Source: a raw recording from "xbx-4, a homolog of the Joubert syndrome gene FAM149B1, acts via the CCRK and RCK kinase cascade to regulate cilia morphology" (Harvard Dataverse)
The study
The authors film GFP-tagged XBX-4, the worm homolog of the Joubert syndrome protein FAM149B1, in sensory cilia of live wild-type worms and dyf-18 mutants (DYF-18 is the worm CCRK kinase), to make kymographs and measure particle velocities.

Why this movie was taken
It is one of several amphid recordings in the dyf-18 mutant. The collection also covers wild type, phasmid and AWA cilia, and includes recordings the authors used as well as ones they filed as not moving or discarded, so movement should not be assumed. The view is the head of a live worm. Grey is XBX-4::GFP, expressed from the xbx-4 promoter (promoter and tag order inferred from the file name); dendrites and tissue autofluorescence may also appear. One channel (488 nm), single plane, full field 512 x 512 px at 0.133 µm per pixel; 133 frames about 0.301 s apart, 0 to 39.7 s. No stimulus is recorded; age, immobilisation and orientation are unknown. Contrast is fixed with gamma 0.5, light smoothing and no bleach correction; the brightest spots may clip. The stack was probably motion-aligned, so shifting black edges and whole-image jumps or rotations may be artefacts. Structures leaving the plane cannot be followed.

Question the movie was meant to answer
Where is XBX-4::GFP in amphid cilia of a dyf-18 mutant, and does any of it move along them, in which direction and how fast?

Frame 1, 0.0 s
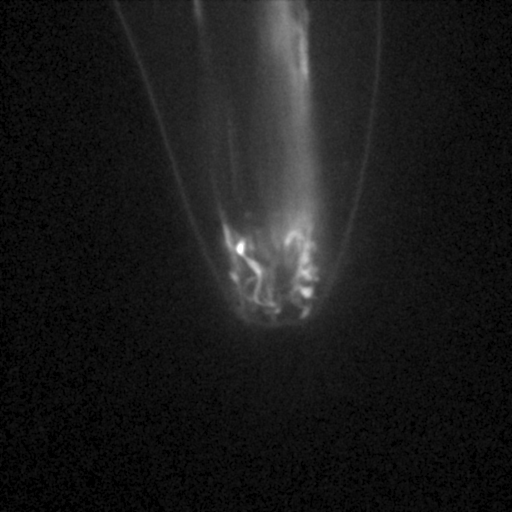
The nose of this worm carries the paired amphids, its main chemosensory organs. Each has twelve sensory neurons whose dendrites end in cilia; some cilia run through a glial channel to the outside, while others are embedded in the sheath glia. Cilia make no protein, so in other work kinesin-2 motors carry intraflagellar transport (IFT) trains and cargo from base to tip, and dynein brings them back. DYF-18 is known to act with the MAK-family kinase DYF-5 to restrain cilium length and keep IFT and axonemal microtubules in order. The experiment asks whether XBX-4 still enters cilia without DYF-18, and whether it travels along them.

XBX-4::GFP is concentrated in the last 13 µm or so before the nose tip, so loss of DYF-18 has not kept it out of the ciliary region. Faint lines behind are probably dendrites; the broad haze beside them may be out-of-focus dendrites or autofluorescence. In one amphid, a bright swelling, possibly a ciliary base or a local pile-up, continues into a kinked process reaching toward the nose. The opposite group contains a hook and a row of clumps. Such bends fit misshapen mutant cilia, although overlapping ciliary types could contribute. One frame cannot show transport.

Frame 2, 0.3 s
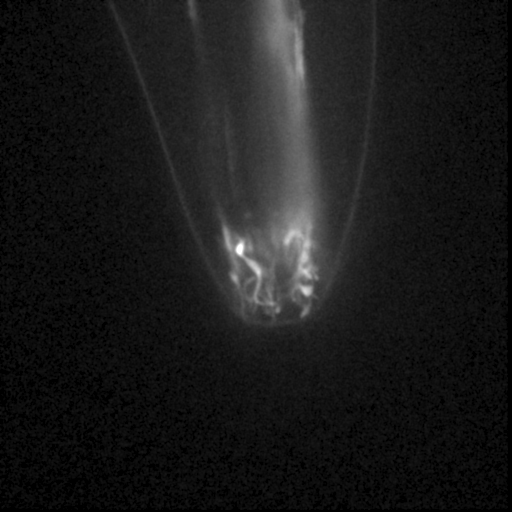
XBX-4 keeps the same arrangement in both amphids over this 0.3 s: the bright swelling, the kinked process leading from it, the opposite hook and the row of clumps all persist, with no particle that can be followed along a cilium. The tissue behind the nose swings sideways by up to about 0.7 µm while the nose tip stays almost in place. The cuticle outline and dendrites tilt with it, so this is a small head movement or leftover alignment rotation, not transport within dendrites.

The interval is too short to rule out IFT. In wild-type amphid cilia, anterograde trains typically travel at about 0.7 to 1.3 µm/s, so one would advance only 0.2 to 0.4 µm here, close to the blur of a single spot. A large, slowly exchanging pool of XBX-4 could also hide a few moving molecules. Small brightness differences among the clumps probably reflect tilt or focus.

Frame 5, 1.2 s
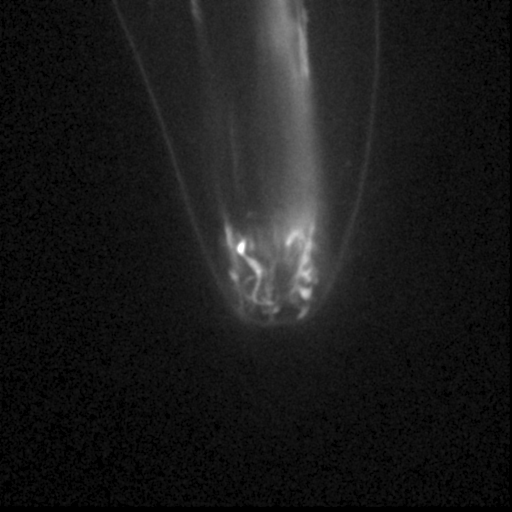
XBX-4 remains held in the same ciliary structures through 0.9 s, long enough for a wild-type anterograde train to advance about 0.6 to 1.2 µm. What moves is the head: it swings back by about 1.4 degrees, carrying dendrites and cuticle about 0.6 µm sideways and the opposite clumps about 0.3 µm noseward. The bright swelling shifts only about 0.2 µm, but frame alignment probably helps keep it in place. Better evidence for a stationary pool is that XBX-4 keeps its place relative to neighbouring cilia and their bends. The swelling may be a ciliary base or a local accumulation where XBX-4 is anchored or enters faster than it leaves. Unchanged brightness does not exclude steady exchange through such a pool.

The finer edges of the opposite clumps soften, mostly because the cilia are caught in mid-swing, while a faint speck near the body wall becomes clearer, so a small focal shift may add to this. Neither implies redistribution of XBX-4. No separate particle can be followed along a cilium or dendrite, but weak trains could still be hidden among these bright, overlapping processes.

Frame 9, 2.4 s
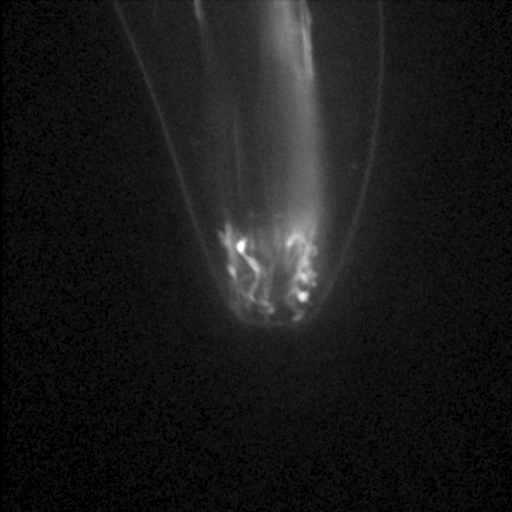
The head swings by about 1.4 degrees while the ciliary pools of XBX-4 keep their places relative to one another, so the changes by 2.4 s are cilia being moved and tilted, not cargo moving along them. The swelling and its kinked process persist. Beside them, a second prong appears next to the outer process, the fine curved branch by the kinked process fades, and the opposite clump nearest the nose becomes rounder and brighter. These changes come mostly in the last 0.3 s, when the head moves fastest, and in both amphids at once. Blur during the swing could fade the thin branch, whereas the prong needs a roll or focal shift bringing another cilium into view.

The clump shifts roughly 0.5 µm noseward while the swelling moves slightly the other way, and the dendrites behind move about 0.5 µm sideways. That pattern is a rotation centred near the swelling. The clump's apparent speed is within the range of IFT, but a shift shared by the surrounding tissue is not a transport track. The prong probably belongs to another ciliary branch, not a newly grown one. No train can be followed here, although a wild-type train could have advanced about 0.8 to 1.6 µm.

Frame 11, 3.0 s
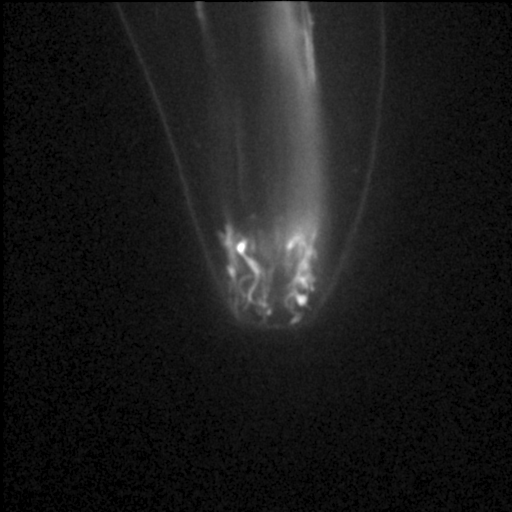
The fine curved ciliary branch beside the kinked process is back by 2.7 s and still there at 3.0 s, so its loss at 2.4 s was momentary and probably due to blur or focus while the head swung. Its XBX-4 signal returns along a few micrometres within 0.3 s, whereas IFT would need seconds to refill that length, and a cilium could not lose and rebuild it so fast. The return is not a simple reversal, because the second prong by the outer process also stays visible, so the head has settled at a slightly different tilt.

The head turns a further 0.8 degrees or so in the same direction. The clump nearest the nose shifts about another 0.5 µm noseward, but the nose outline moves about 0.3 µm and the swelling 0.1 to 0.2 µm, so most of this is head motion. XBX-4 still sits mainly in persistent pools. No train can be followed, though a weak one crossing such overlapping cilia would be easy to miss.

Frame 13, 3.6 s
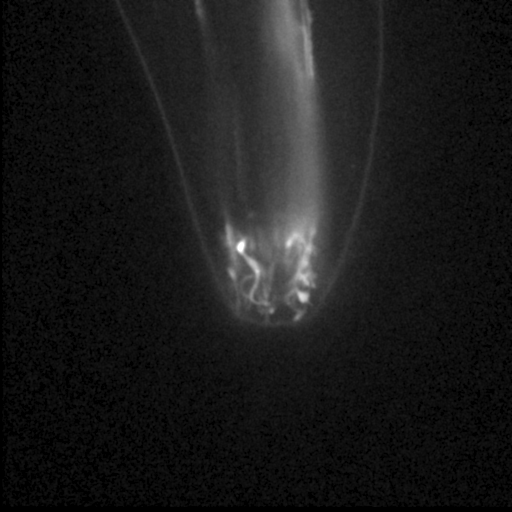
The XBX-4 pools stay attached to the same amphid cilia while the head moves around them. The clump nearest the nose now slips back about 0.4 µm, reversing part of its earlier noseward shift, and the nose margin retreats with it while the swelling hardly moves. This shared reversal weakens IFT as an explanation for the clump's earlier displacement. A slight head tilt probably dominates, perhaps with a little compression of the nose tissue.

The second prong beside the outer process has faded by 3.6 s, while a fine straight process between the two amphids becomes clearer. The prong's brief appearance fits a ciliary branch moving through the focal plane better than growth. The curved branch and kinked process persist, so XBX-4 remains distributed along them.

At wild-type speed, an anterograde train would have advanced roughly 0.4 to 0.8 µm. None can be followed, but tissue motion of similar size could mask a weak one.

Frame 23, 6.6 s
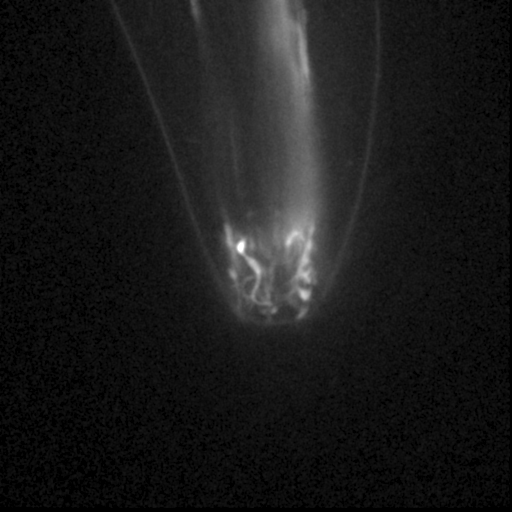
XBX-4 stays in the same ciliary pools through the longest interval so far, and the only clear movement is a new swing of the head. From about 4 to 6 s the head is almost still, and the swelling, clumps and far end of the kinked process all hold within about 0.15 µm of one another. In those 2 s a wild-type anterograde train would travel about 1.4 to 2.6 µm, yet no spot can be followed out of the swelling or along the kinked process. This strengthens the case for a persistent or slowly exchanging pool, anchored or continually replenished. Weak trains, or trains in the crowded opposite amphid, could still be missed.

From about 6.3 s the head turns by roughly 1.4 degrees, moving the dendrites and cuticle behind the cilia by about 0.6 µm. The swelling stays nearly fixed because it lies close to the centre of this turn in the aligned recording. The opposite clump nearest the nose becomes narrower and, with the streak ahead of it, shifts slightly back from the nose margin. The turn accounts for nearly all of this, without cargo leaving the clump.

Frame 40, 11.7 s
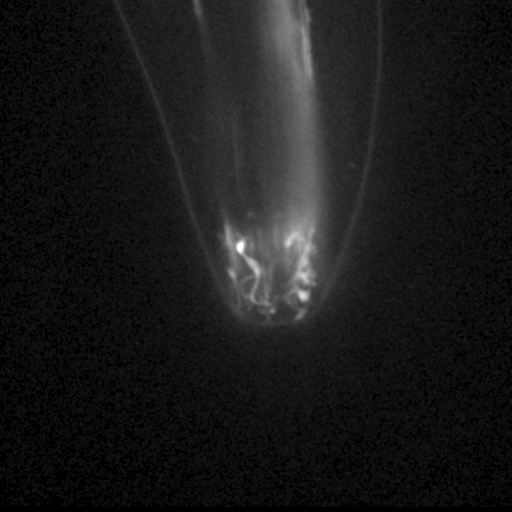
The head makes a slow swing and returns, while XBX-4 stays parked in the same amphid structures. The turn begun at 6.3 s reaches about 2 degrees by 7.5 to 8.5 s, then unwinds in steps, most of it by 9.9 s and the rest at the end. The dendrites behind follow, moving about 0.3 µm further aside before coming back, and the opposite clump nearest the nose retreats about 0.2 µm and then recovers. Such motion is several times slower than IFT and is shared by cuticle, dendrites and both amphids.

A wild-type anterograde train would cover about 3.6 to 6.6 µm in this time, much of a channel cilium's length. Yet the kinked process keeps its bends, the opposite hook and clumps persist, and no spot can be followed from base to tip or back, even once head rotation is allowed for. This argues against the visible bulk of XBX-4 moving together, but not against faint trains or rapid exchange of molecules. At the end the kinked process and clumps soften slightly as the head swings quickly, while faint specks behind the cilia and near the body wall become clearer. Motion blur with a small focal shift fits this better than XBX-4 leaving the cilia.

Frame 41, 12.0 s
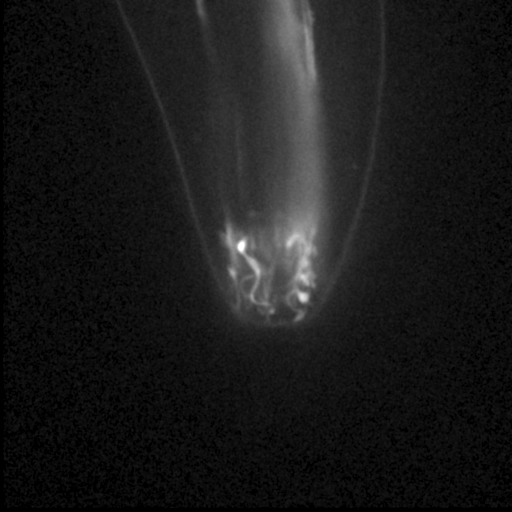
The head keeps turning, by about 0.8 degrees in 0.3 s, while the XBX-4 pools stay in place within the cilia. The kinked process and its curved branch look slightly crisper and the faint speck behind the cilia blurs, so the softening at 11.7 s was mainly motion and focus. Bleached GFP would not recover this way within 0.3 s, and transport would not sharpen several cilia together, so bleaching contributed little.

The second prong beside the outer process also becomes faintly visible again, supporting the view that it is a persistent ciliary branch that tilts in and out of the plane rather than one that grows and retracts. The cuticle and dendrites behind swing sideways by about 0.4 to 0.5 µm and the opposite clump shifts about 0.2 µm noseward, while the swelling moves less than 0.2 µm, consistent with the turn. A wild-type anterograde train would advance just 0.2 to 0.4 µm here, so this step alone cannot test for transport, and no train can be followed.

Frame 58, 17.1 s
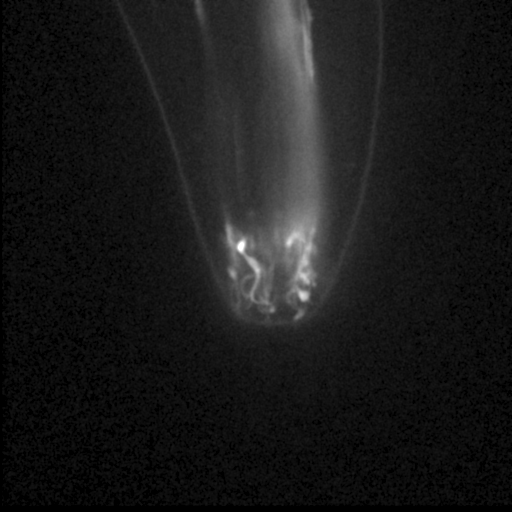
XBX-4 stays in the same amphid pools for another 5 s, while the nose tissue makes a small, reversible movement around them. By 12.9 s the clump nearest the nose has drawn back roughly 0.5 µm and become rounder, the far end of the kinked process has changed shape, and the nose margin looks scalloped. Most of this has reversed by 13.8 s, while the swelling hardly moves. Cilia in both amphids deform together with the nose margin, so a brief lip or nose movement, perhaps with a focal change, explains this better than retrograde transport.

The curved branch then settles into a clearer loop beside the kinked process, while the second prong fades again, supporting a tilt in and out of focus. A wild-type anterograde train could have covered about 3.6 to 6.6 µm, yet no spot can be followed along either process. The swelling shows no obvious loss, but possible clipping could hide modest exchange or bleaching.

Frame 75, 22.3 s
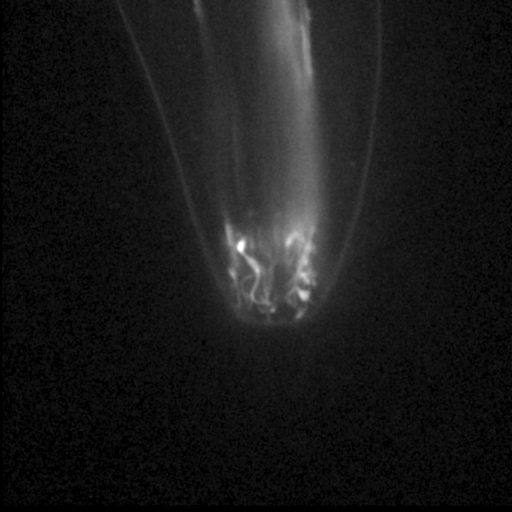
XBX-4 remains in the same amphid structures for another 5 s, and this includes the steadiest stretch so far. Until about 19.9 s the head is almost motionless, and the clumps, the kinked process and the swelling all hold within 0.2 µm, so transport is not masked by tissue motion. A wild-type anterograde train would have covered about 2 to 3.6 µm in those 2.8 s, yet no spot can be followed toward the tip or back to the base. A moving spot adding about a fifth to the local brightness of the kinked process should have stood out; one of a tenth or less could be missed. This favours retention of much of the visible pool, but balanced entry and exit would look the same, and photobleaching recovery would be needed to tell them apart.

The head then turns by about 0.6 degrees, moving the dendrites by up to 0.4 µm before partly returning. The curved branch's loop becomes less distinct, the clump nearest the nose looks more irregular, and the outer process beside the swelling sharpens. A faint speck near the body wall also becomes clearer by 18.0 s and then stays put. Changes this small fit a slight tilt or focal change better than redistribution of XBX-4.

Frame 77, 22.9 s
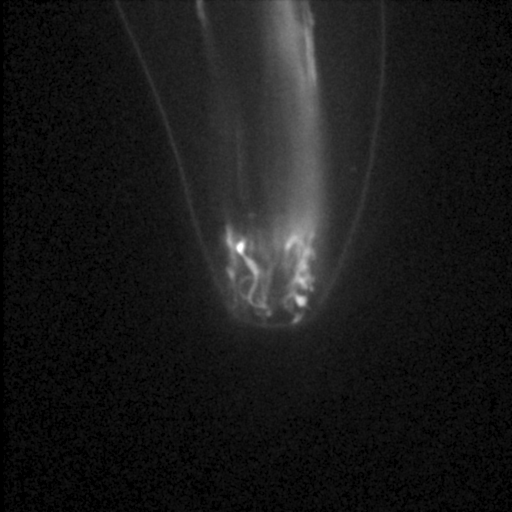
The opposite amphid is carried noseward with its tissue, while XBX-4 keeps its overall arrangement within the cilia. The clump nearest the nose barely moves until 22.6 s, then advances about 0.7 µm in the next 0.3 s. That is more than 2 µm/s, faster than typical wild-type anterograde IFT. The streak ahead of it moves the same way, the hook follows by roughly 0.4 µm, and the swelling by only about 0.2 µm. Dendrites and cuticle behind tilt about 0.5 µm.

Neighbouring cilia shifting together, by unequal amounts, suggest a head tilt plus local deformation of the nose, rather than cargo running along one axoneme. The clump also becomes rounder and brighter, much as it did at 2.4 s, and the curved branch's loop sharpens, which probably reflects cilia returning to a similar focal position. No separate train can be followed; one moving at wild-type speed would have covered only 0.4 to 0.8 µm, within this tissue motion.

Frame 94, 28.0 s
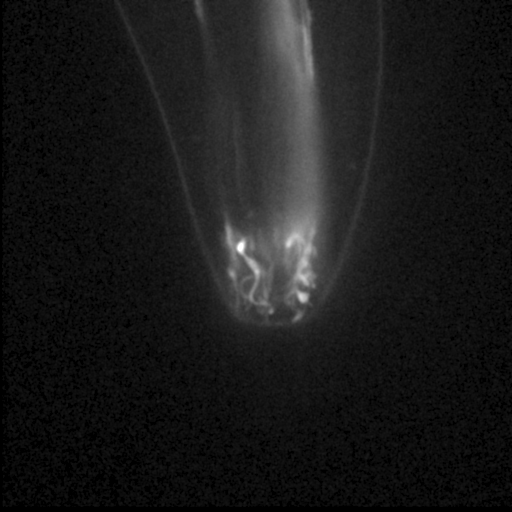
The head settles back and then swings out and back once more, with XBX-4 still held in the same ciliary structures. Between 23.8 and 24.7 s the opposite clump nearest the nose retreats by about 0.5 µm as the head turns back by about 0.9 degrees. After a second of rest it moves about 0.5 µm noseward again by 26.5 s, as far as in the first swing, and returns by 27.4 s. The hook and nose margin follow each time, the dendrites shift by 0.4 to 0.5 µm, and the swelling moves only about 0.1 µm. Tissue on both sides repeats the excursion, so this is head motion rather than IFT in either direction.

The second prong beside the outer process shows faintly again during the second swing and fades after it, which fits a neighbouring branch tilting into focus. The kinked process and its curved branch persist, and no spot can be followed along them, although a wild-type anterograde train could have covered about 3.6 to 6.6 µm. The persistent pool remains the dominant visible population, but it could still conceal weak trains or balanced exchange.

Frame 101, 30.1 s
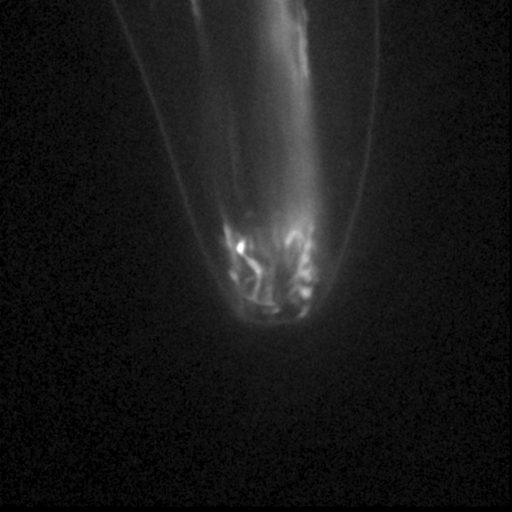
The XBX-4 pools hold almost still for about 1.8 s, then the whole head swings abruptly and carries the cilia with it. Up to 29.8 s the swelling, kinked process and clumps keep their places within about 0.2 to 0.3 µm, long enough for a wild-type anterograde train to advance about 1.3 to 2.3 µm, yet none can be followed.

Between 29.8 and 30.1 s the head turns by about 1.4 degrees. The clump nearest the nose and the streak ahead of it shift back and sideways by roughly 0.4 and 0.6 µm, while the dendrites behind move about 0.6 µm the other way and the swelling only about 0.2 µm. That pattern is a rotation centred near the swelling, whose steadiness probably owes much to image alignment and so says little about firmer anchoring of the ciliary bases. The far end of the kinked process looks like a short bar and its curved branch is indistinct, but every fine structure is softened at this moment, so motion blur is the likelier cause than bending. Both amphids, the dendrites and the cuticle move together, so this is not retrograde IFT. A brief head-muscle contraction could drive it, though muscle activity is not recorded here.

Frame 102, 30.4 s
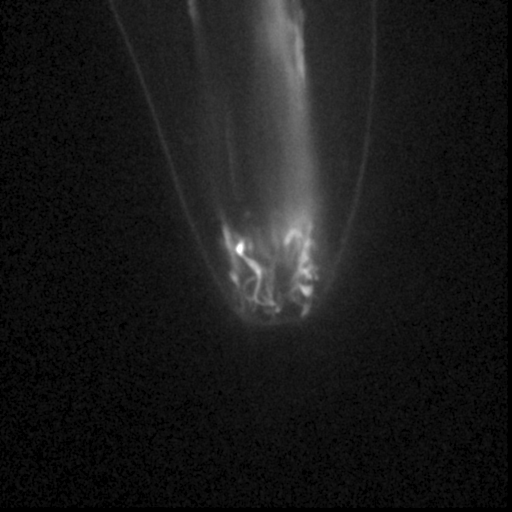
The head swings further in the same direction, by about another degree, while XBX-4 stays in its existing pools. The dendrites and cuticle behind move another 0.5 µm aside, the clump nearest the nose shifts back by about another 0.3 µm, and the swelling moves only about 0.1 to 0.2 µm. The nose tissue has therefore not begun to recover.

The cilia nevertheless regain their normal outlines. The bar at the far end of the kinked process reads as a curl again, the curved branch beside it reappears as a loop over a few micrometres, and small specks sharpen beside the opposite clumps. Refilling that length by IFT would take seconds, and these shapes return while the head is still displaced. Their loss at 30.1 s was therefore mainly blur in mid-swing, not ciliary bending or loss of XBX-4. The clump looks more angular, probably from the new tilt. No train can be followed, and a wild-type one would have advanced only 0.2 to 0.4 µm.

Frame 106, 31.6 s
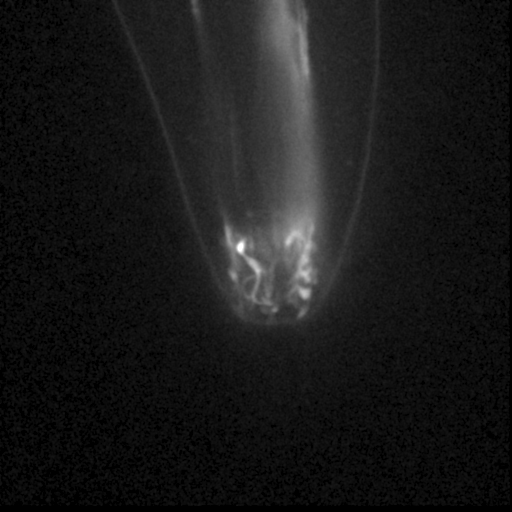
The head reaches the end of its swing and starts back, while XBX-4 stays in the same ciliary pools. It is furthest over at about 30.7 s, holds to 31.0 s, then returns by about 1.3 degrees by 31.6 s. The clump nearest the nose regains roughly 0.4 µm of its lost ground, about half of it before 31.3 s and half after. Over the same time the dendrites and cuticle behind swing back by about 0.6 µm, and the swelling shifts about 0.2 µm the other way. Anterograde IFT would not displace the surrounding tissue in this way.

The kinked process and its looped branch persist but soften, and the small specks beside the opposite clumps become less distinct, mainly because the head is moving quickly at 31.6 s. A wild-type anterograde train could have advanced about 0.8 to 1.6 µm, yet no spot can be followed along either process, although weak trains could still be hidden by the bright pools.

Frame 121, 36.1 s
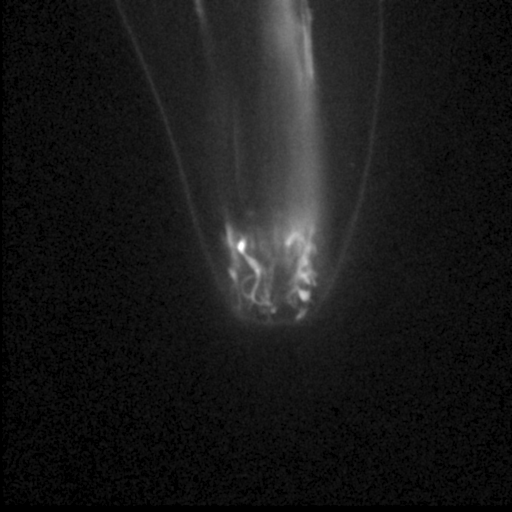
The head finishes its return and then lies quiet, with XBX-4 in the same ciliary pools for another 4.5 s. By 31.9 s the clump nearest the nose has moved about 0.2 µm noseward and the dendrites about 0.3 µm back, completing most of the swing. From about 32.5 to 35.5 s nothing moves by more than 0.2 µm, so tissue motion can hardly mask transport. A wild-type anterograde train would have covered about 2 to 4 µm in those 3 s, yet the kinked process keeps its bends and no spot can be followed along it or its looped branch. A largely retained or evenly exchanging pool still fits best, though weak trains could be hidden.

The far end of the kinked process and the edges of the opposite clumps regain detail as soon as the head slows, so their softening at 31.6 s was mainly motion. A slight further turn at the end shifts the dendrites about 0.2 µm. A faint dendrite-like line behind the cilia also becomes clearer, but no particle can be followed along it, so delivery of XBX-4 to the ciliary base is not resolved here.

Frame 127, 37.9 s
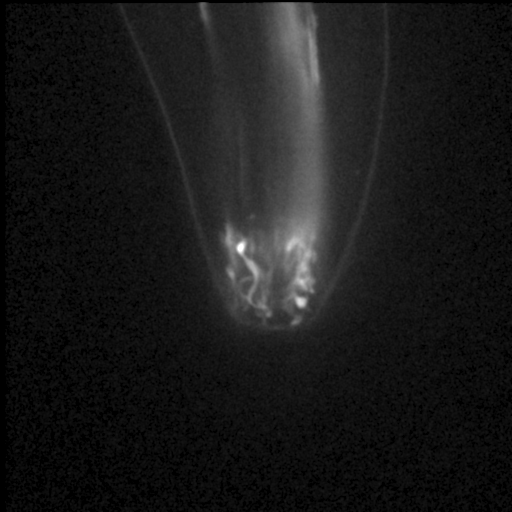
The head swings the other way, by about 2 degrees, and carries the opposite amphid noseward while XBX-4 stays in its existing ciliary pools. Until 37.6 s the clump nearest the nose drifts only about 0.2 to 0.3 µm. It then moves roughly 0.7 µm noseward in one 0.3 s step, becoming rounder as it did at 2.4 and 22.9 s. The streak ahead of it and the nose margin advance with it, for a total near 0.9 µm at the clump, while the swelling shifts about 0.2 to 0.3 µm. The dendrites, cuticle and body-wall speck also move by 0.6 µm or more. Rotation about the swelling accounts for most of the clump's shift; the 0.2 µm or so left over may be local stretch of the nose or bending of the head.

The clump's rounded shape recurs when the head lies toward this side, which suggests a repeated tilt rather than XBX-4 collecting in the clump. The far end of the kinked process loses detail at 37.6 s, while the head is moving fast, and regains it at 37.9 s. A wild-type anterograde train could have covered about 1.3 to 2.3 µm, but none can be followed.

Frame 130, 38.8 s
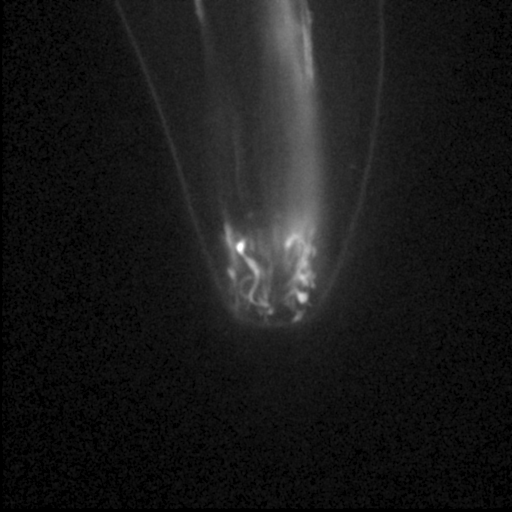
The head swings back by about 1.7 degrees, undoing most of the shift seen by 37.9 s, while XBX-4 stays in its ciliary pools. The clump nearest the nose holds until 38.2 s, then retreats by roughly 0.6 µm in two similar steps. The streak ahead of it withdraws by about 0.5 to 0.6 µm and the nose margin by about 0.4 µm, but the swelling moves only about 0.1 µm. The dendrites behind return by about 0.8 µm, all of it after 38.2 s. Reversal of tissue and cilia together supports head movement over IFT in either direction.

The clump loses its rounded shape as the opposite hook and the looped branch sharpen, which again fits cilia changing tilt rather than XBX-4 leaving the clump. The body-wall speck also becomes clearer. A wild-type anterograde train would have advanced about 0.6 to 1.2 µm, but none can be followed, and tissue motion of this size could hide a weak one.

